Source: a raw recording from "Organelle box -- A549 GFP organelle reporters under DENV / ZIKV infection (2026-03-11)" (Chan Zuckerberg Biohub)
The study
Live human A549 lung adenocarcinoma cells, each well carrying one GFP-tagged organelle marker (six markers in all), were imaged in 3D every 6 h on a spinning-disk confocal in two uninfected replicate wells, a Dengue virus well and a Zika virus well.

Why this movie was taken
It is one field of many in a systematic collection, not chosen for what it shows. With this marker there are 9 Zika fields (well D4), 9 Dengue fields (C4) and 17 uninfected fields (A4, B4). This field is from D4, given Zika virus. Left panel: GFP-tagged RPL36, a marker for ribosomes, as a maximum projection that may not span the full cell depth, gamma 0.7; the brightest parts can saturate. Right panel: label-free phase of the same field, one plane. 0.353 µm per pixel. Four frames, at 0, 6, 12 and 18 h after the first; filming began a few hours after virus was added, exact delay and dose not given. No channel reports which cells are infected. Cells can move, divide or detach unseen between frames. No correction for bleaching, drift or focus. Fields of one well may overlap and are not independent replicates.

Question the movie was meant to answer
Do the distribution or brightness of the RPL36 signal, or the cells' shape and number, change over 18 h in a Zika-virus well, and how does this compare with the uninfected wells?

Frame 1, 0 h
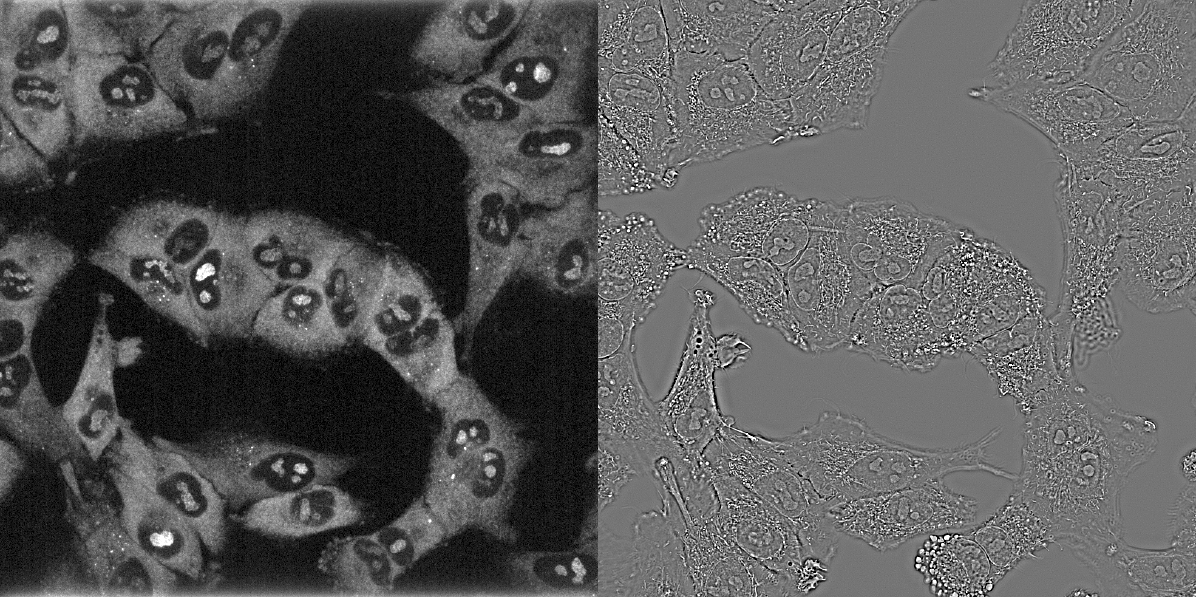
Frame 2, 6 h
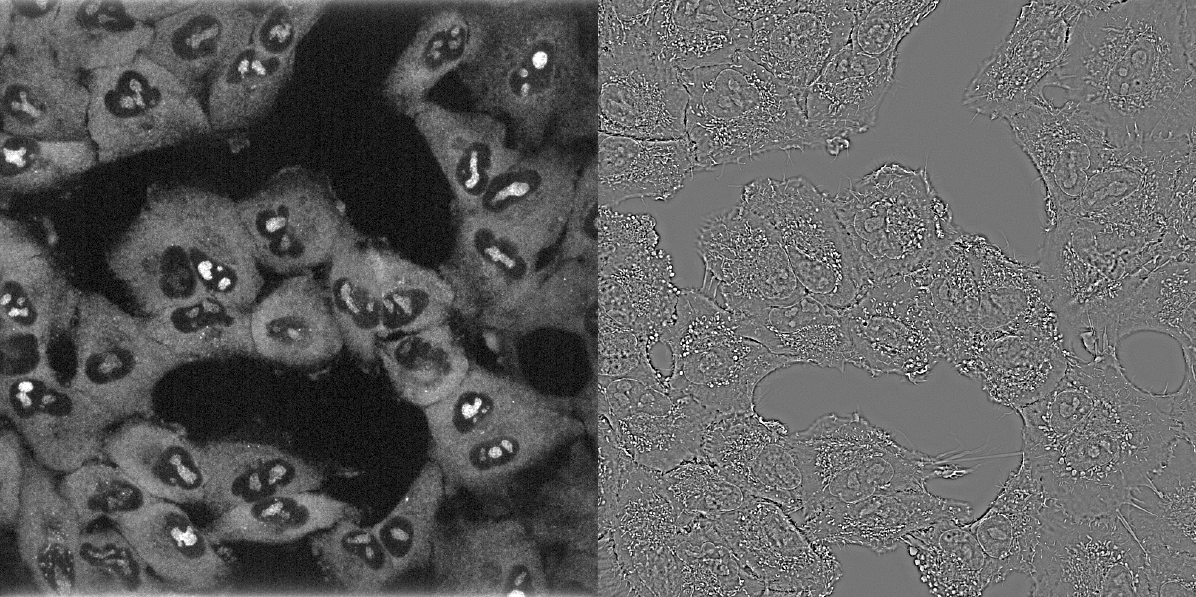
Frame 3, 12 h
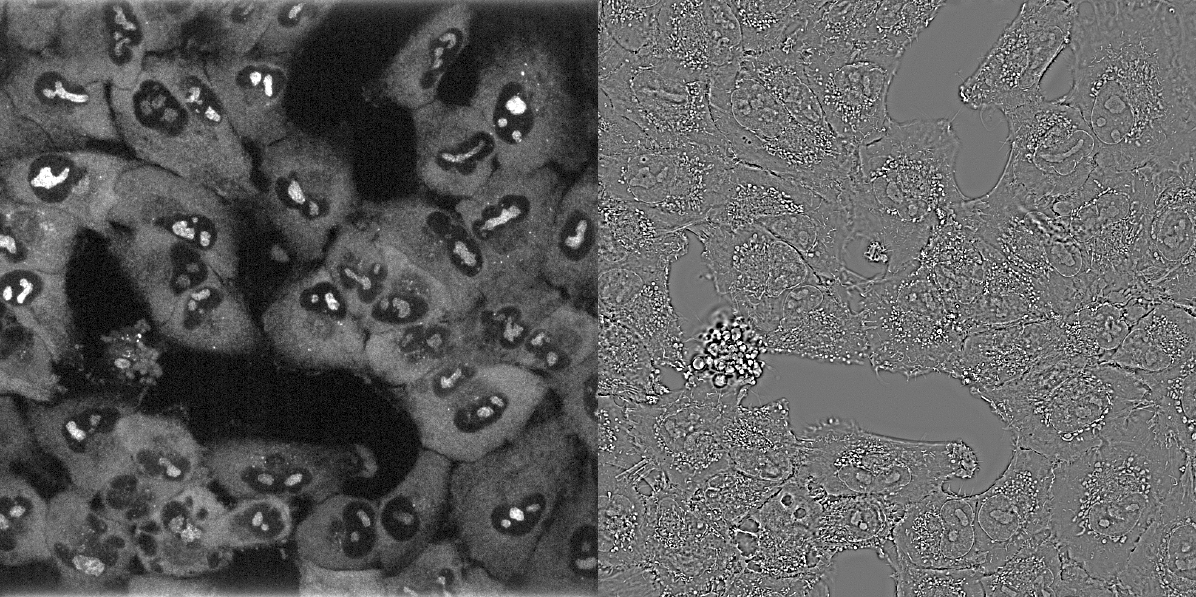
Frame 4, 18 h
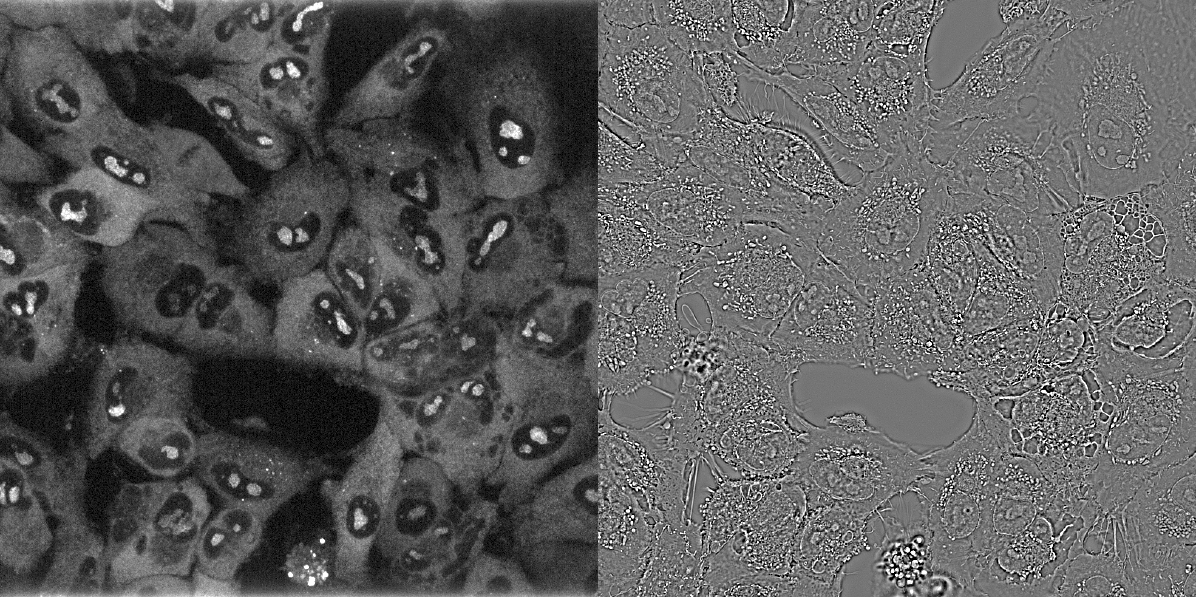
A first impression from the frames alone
A focus of cells fills with RPL36-excluding compartments within one 6 h interval. Seen: one cell is packed with rounded, RPL36-free compartments that form a honeycomb in phase, and a nearby cell has a ring of them; nothing so prominent was there at 12 h. Known: Zika can cause ER-derived, paraptosis-like vacuolation in other human cells. Inference: the clustering in space and time fits spread between neighbours or a shared local stress. Ribosomes bind rough ER, so a swollen ER cistern might carry an RPL36 rim and a swollen endosome should not. No such rim can be judged at this resolution, but this marker could provide that test.

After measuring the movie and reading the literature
Zika-well lung cells fill with clear vacuoles
In a well given Zika virus, at least five attached lung cells in two of three fields opened were filled or ringed with large clear bubbles by 18 h, against none in two uninfected fields and one dengue field; this fits a Zika effect reported in other human cells, but infection of these cells was not shown.

What cannot be tested comes first: nothing here shows which cells are infected, whether the vacuoles come from the ER, or whether a second Zika well does the same. The comparison was by eye and not blind.

Most cells in this field crowd together over 18 h and keep a ribosome-bright cytoplasm and bright nucleoli. In the last frame three cells on the right differ: one is packed with clear polygonal compartments, one has a ring of about eight, and one between them holds a large crescent. The compartments are bright-edged smooth patches in phase and holes in the RPL36 signal. In the honeycomb and ring cells, 15 of 16 sampled lumens are clearly dimmer than nearby cytoplasm. A maximum projection tends to fill such holes, so it is unlikely to have made them. The honeycomb cell, matched by its long nucleolus, showed none at 12 h, although focus was not corrected.

The first reader's picture of one sudden focus needs narrowing: a lower-left cluster already had smaller vacuoles at 12 h.

In ZIKV_3 two more cells are unmistakable at 18 h, a honeycomb and a giant septate vacuole, and none was seen at 0 or 6 h. ZIKV_8 is ambiguous. That is at least five cells in two of three Zika fields, against none in two uninfected fields and one dengue field. As fields alone this would arise by chance one time in five, and all Zika fields share a well.

The automatic count is mixed. Closed compartments reach 19-33 in Zika, 18 in dengue and 2-4 in uninfected fields. When they must also be dark in GFP, the numbers are 23, 12 and 10 for Zika, 11 for dengue and 0 for both uninfected fields. Dying cells are counted too. It therefore supports a difference from uninfected fields, not one from dengue.

The best explanation is the vacuolation reported after Zika in neural progenitors, and by citation in HeLa cells, fibroblasts and astrocytes, where it is attributed to the ER. Swollen endosomes remain open: A549 can make such vacuoles under a drug. The proposed RPL36 rim test gave no verdict: septa (0.154) exceed lumens (0.132) but stay below cytoplasm (0.17-0.22), so no bright coat is seen. Spread between neighbours is untested.

The dataset record does not mention vacuoles. Passages read from two papers on Zika in A549 return none either, but the primary paper could not be opened. What remains new is modest: a live view of a known kind of change in A549. Blind counts in all fields and the LAMP1 wells are the next step.

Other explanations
(1) Swollen endosomes, macropinosomes or lysosomes (methuosis-like), with or without virus. For: large phase-lucent vacuoles; KRAS-mutant A549 does this under a drug (PMC9267113, abstract). Against: nothing here decides. Rim test: honeycomb septa 0.154, lumens 0.132, cytoplasm 0.17-0.22; septum-GFP correlation only 0.17, highest at zero shift. No bright ribosome coat is seen, which if anything counts against a thick rough-ER coat, but blur in a maximum projection prevents a verdict. As the compartment's identity: about 0.35. (2) Well-level stress, crowding, medium or light. For: one well; Zika fields look denser. Against: not seen by eye in the 3 non-Zika fields on the same schedule, each also single or few per well. As the cause: about 0.2. (3) Ordinary dying cells or blebs. Explains the rounded bodies and many detector hits, including dengue; not the flat honeycomb and ring cells. About 0.07. (4) Lobed nuclei or micronuclei. Applies to some dark bodies in GFP of ZIKV_3 and ZIKV_8; not to the honeycomb, which lies outside the nuclear outline in phase. (5) Neighbour-to-neighbour spread or shared local stress: not tested; 3 cells in one place and a cluster elsewhere do not exclude chance.

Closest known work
Nearest opened: PMC9555206 (passages): Zika-induced vacuoles in human neural progenitors by electron microscopy, more at 72 h, reduced by heparin; it also cites ER-derived vacuolation and paraptosis-like death in HeLa cells, fibroblasts and astrocytes. Same: many vacuoles after Zika in human cells. Differs: cell type, fixed electron microscopy, infection shown. What is left as new: only the live view in A549 with a ribosome marker. PMC5470047 (Monel et al. 2017, the primary report): tried, not in the open collection; whether it includes A549 or dengue could not be checked. PMC7697661 (not opened, abstract): vacuoles in Zika-infected neural progenitors. PMC7508361 (not opened, opening text): Zika in myoblasts, caspase-independent effect; text cut off before any mention of vacuoles. PMC7349056 (opened, passages): Zika in A549; apoptosis mainly without RIG-I; no passage on vacuoles returned. PMC13288479 (opened, passages): Zika in A549 clusters replication vesicles on one side of the nucleus by 24 h; no vacuole passage returned. PMC9267113 (not opened, abstract): drug-induced macropinosome vacuoles in A549.

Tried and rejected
Phase-lumen detectors and the strict filter: insensitive to visible vacuoles. Ridge-based count: higher in Zika than uninfected at every threshold in total count at 18 h, but unspecific, threshold-dependent and not separating dengue once GFP-dark is required; supporting only. Rim test: no verdict. Field overlap by phase correlation: uninformative, trivial peaks. Spread of phase grey levels, 0 to 18 h: Zika 28.7-30.2 to 37.4-40.0, dengue 27.6 to 31.9, uninfected 24.8-26.2 to 28.8-29.8; confounded by crowding and different at the start. Image processing: GFP saturation is below 0.2% and makes no dark holes. A maximum projection tends to fill holes, not create them, but may not span the cell depth, and it blurs thin rims. Phase is one reconstructed plane that can sharpen edges, and focus was not corrected, so a vacuole could be out of plane at 12 h; the GFP of the matched honeycomb cell also shows none then, which makes a pure focus shift unlikely but not excluded. With 6 h gaps, onset is known only to an interval.

